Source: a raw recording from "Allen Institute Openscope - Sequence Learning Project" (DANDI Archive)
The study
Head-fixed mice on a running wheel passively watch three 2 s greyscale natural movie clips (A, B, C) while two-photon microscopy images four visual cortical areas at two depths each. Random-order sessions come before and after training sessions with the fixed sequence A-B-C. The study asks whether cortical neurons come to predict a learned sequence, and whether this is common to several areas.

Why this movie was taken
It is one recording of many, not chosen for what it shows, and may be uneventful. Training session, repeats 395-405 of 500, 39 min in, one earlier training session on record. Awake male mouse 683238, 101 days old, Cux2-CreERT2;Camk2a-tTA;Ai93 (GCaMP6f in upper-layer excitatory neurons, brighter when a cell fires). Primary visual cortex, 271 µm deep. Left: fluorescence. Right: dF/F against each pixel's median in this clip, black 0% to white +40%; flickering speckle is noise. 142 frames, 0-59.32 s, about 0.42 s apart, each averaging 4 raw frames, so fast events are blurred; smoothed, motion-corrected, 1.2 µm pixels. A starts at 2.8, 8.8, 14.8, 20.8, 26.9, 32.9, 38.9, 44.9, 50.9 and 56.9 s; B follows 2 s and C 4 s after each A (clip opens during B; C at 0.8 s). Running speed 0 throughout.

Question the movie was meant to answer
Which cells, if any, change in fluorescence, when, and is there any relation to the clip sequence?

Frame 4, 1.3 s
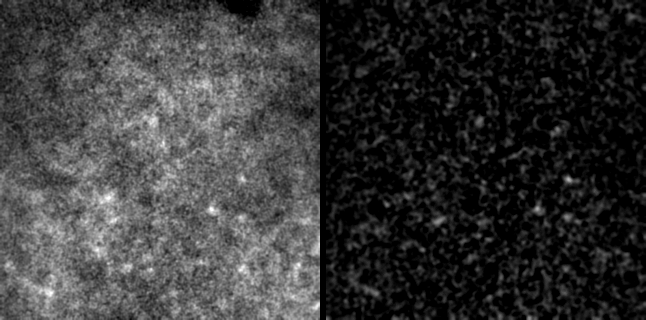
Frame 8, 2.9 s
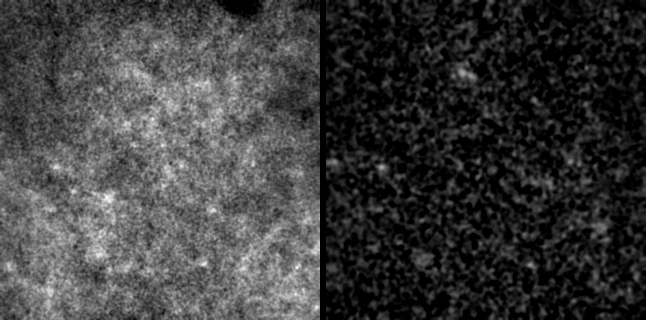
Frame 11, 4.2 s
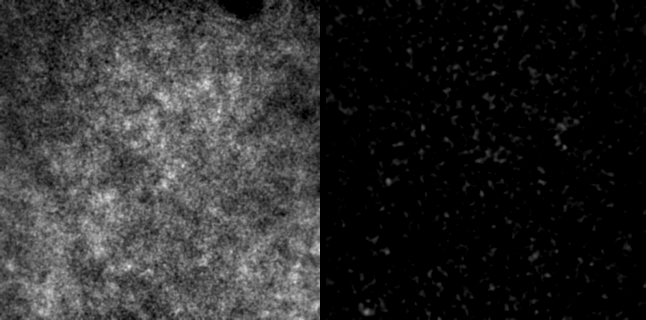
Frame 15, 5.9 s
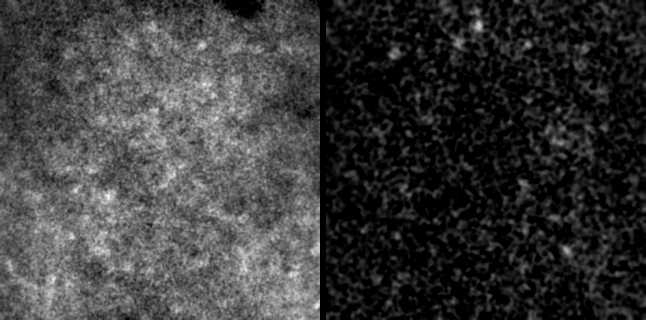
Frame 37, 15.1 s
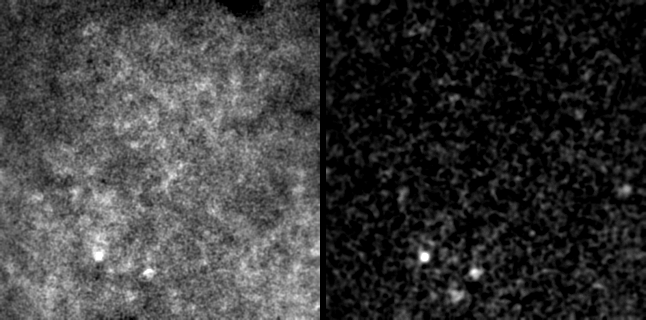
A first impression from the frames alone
Three separated neurons tied to the end of B fire together on some repeats and fail together on others. Frames: the central cell's site is bright at 6.7, 18.5 and 48.8 s, each within about 0.4 s before C, and the notes add 0.8 and 30.7 s. The 18.5 s event was not noted. At 18.5 s the central and lower-edge cells are already up while the rightmost cell is not; it follows at 18.9 s. All three are active around 18.5-18.9, 30.3-30.7 and 48.4-48.8 s. In other repeats only one or two fire (central at 6.7 s, lower-edge at 11.8-12.6 s, rightmost at 24.8 and 37.0 s). Established: shared trial-to-trial gain changes with arousal are common in this cortex. Inference: clip content may set when these cells can fire, while a shared internal state decides whether they fire. The two broadest bursts fall in repeats when all three fired, which fits. Ten repeats are too few to exclude chance.

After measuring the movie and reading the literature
Movie-timed cells skip repeats; joint firing near chance
Two mouse visual-cortex cells fire only near the end of one movie clip on three different days but skip many repeats, and the claim that three such cells switch on together is not shown: the supposed 'central' cell is two cells, and joint firing is not clearly above chance.

What the claim most needs, and lacks, is the full 500 repeats, an eye or pupil record, and the same cells before training. None can be run from these excerpts.

The reader proposed that three cells tied to the end of clip B are switched on and off together by an internal state. The timing is real. Compact events appear at the named spots around the B-to-C change, with field shift under 0.3 px and no repeated frames, and P2, R and Low are strongly phase-locked (p=0.0002 each). But the 'central cell' is two cells 59 um apart, both lit at 6.7 s. The three triple events are therefore two of P2 with the rightmost and lower-edge cells, and one of P1 with them.

Cells firing on 3 to 5 of 10 repeats must sometimes coincide. Two triples were seen against 0.75 expected (p=0.14), and seven pairs against 5.5 (p=0.22). Near-complete gating would probably have shown (pair power 0.91); moderate gating would not (under 0.2). Two measurements lean the reader's way: the number of these cells firing follows how many of 59 other cells fire in the whole repeat (r=0.65, p=0.015, best of eight uncorrected tests), and similarly timed cells share a small correlation (0.07-0.09), weaker the next day. So mild shared gating is open; strong gating is unlikely.

The same field was found on two later days. There the rightmost cell and P2 gave nine events, all near a B end. P1 and the lower-edge cell were silent. In the random-order session the rightmost cell fired at 2 of 7 B ends and 0 of 23 others (p=0.048), P2 at 1 of 7 and 0 of 23 (p=0.23). One event of each came when A followed B, so C itself is not needed. Expectation of C is not excluded, since the mouse had been trained.

Averaging four raw frames could make events up to 0.4 s apart look simultaneous, and short excerpts make coincidences look special; neither creates the compact events or their phase. Raised frame brightness at 30.7-31.6 s may inflate repeat 6.

Sparse, time-locked, unreliable movie episodes are in print for mouse V1 (PMC8397750), as are shared gain (PMC4534383) and noise correlation among similarly tuned cells (PMC13012721). No paper from this dataset was found. This is ordinary V1 behaviour, shown for two cells of one mouse; cause and mechanism are untested.

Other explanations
1. A shared state gates the cells (the reader's view), mild form: about 35%. For: the two correlations above. Against: no trio or pair excess; the next-day same-phase correlation is weaker (0.04-0.05, p 0.06-0.16). Rate-matched power at n=10 is 0.91 (pairs) for near-complete gating, but only 0.09-0.19 for moderate gating, so only strong gating is made unlikely.
2. Learned expectation of C after B: about 7%, untested. The random-order events exclude a response to C's own onset (one B was followed by A; 8 C onsets after A, C or grey gave no R or P2 event), but this mouse was already trained, so B might evoke expectation of C whatever follows. A pre-training session of these cells is needed and was not available.
3. Motion, brightness, neuropil or display: about 3%. Shift <=0.3 px; frame brightness is ordinary at 18.5 and 48.8 s but 7-10% high at 30.7-31.6 s, which may inflate repeat 6.
4. Eye position differing between repeats: cannot be tested here; would be a cause within either reading.

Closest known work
PMC8397750 (opened in passages), nearest: mouse V1, two-photon, repeated natural movie; sparse episodes precise in time, variable between trials, overlapping across neurons, gain varying by episode across weeks. Same: time-locked, unreliable episodes kept across days. Differs: no A-B-C order, and its focus is weeks. Left as new here: nothing beyond these particular cells.
PMC4534383 (opened in passages): gain and offset shared across visual-cortex populations, including awake mice; the known form of the reader's idea, with gratings or plaids.
PMC13012721 (opened in passages): noise correlations above trial-shuffled controls, higher within tuning classes, also with naturalistic videos. Differs: thousands of cells.
PMC10849505 (opened in passages): sequence learning in mouse V1 with activity at omitted stimuli; nearest to rival 2, different stimuli.
PMC10619982 (not opened, search abstract only): movie-fields.

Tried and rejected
- P1 and P2 as one cell: rejected (59 um apart, both lit in frame 17).
- My earlier claim that repeats with a trio have no more activity elsewhere: true of the B-end window (exact p=0.18; 0.09 with full surround subtraction), but the whole repeat leans the other way (p=0.10; count correlation p=0.015). Withdrawn.
- My earlier claim that B followed by A rules out anticipation of C: withdrawn; see rival 2.
- Other members of the opening group: S locks weakly (p=0.027 here, 0.0008 next day, without any z>4 event next day); R2 does not lock (p=0.68; next day 0.21) and has events at other times.
- Correlation between cells of different phase: 0.033 (p=0.09) here, -0.03 next day, 0.12 (p=0.02) in other3.
- Positive control: other3, a mouse that ran, same-phase r=0.30, p=0.002; 0.17, p=0.04 on 3 repeats.
Limits: cells, window and threshold were chosen after seeing the main movie; 10 repeats of 500; 4-frame averaging (0.42 s) and indicator decay blur order and make events look simultaneous; dF/F against this clip's median hides steady activity.

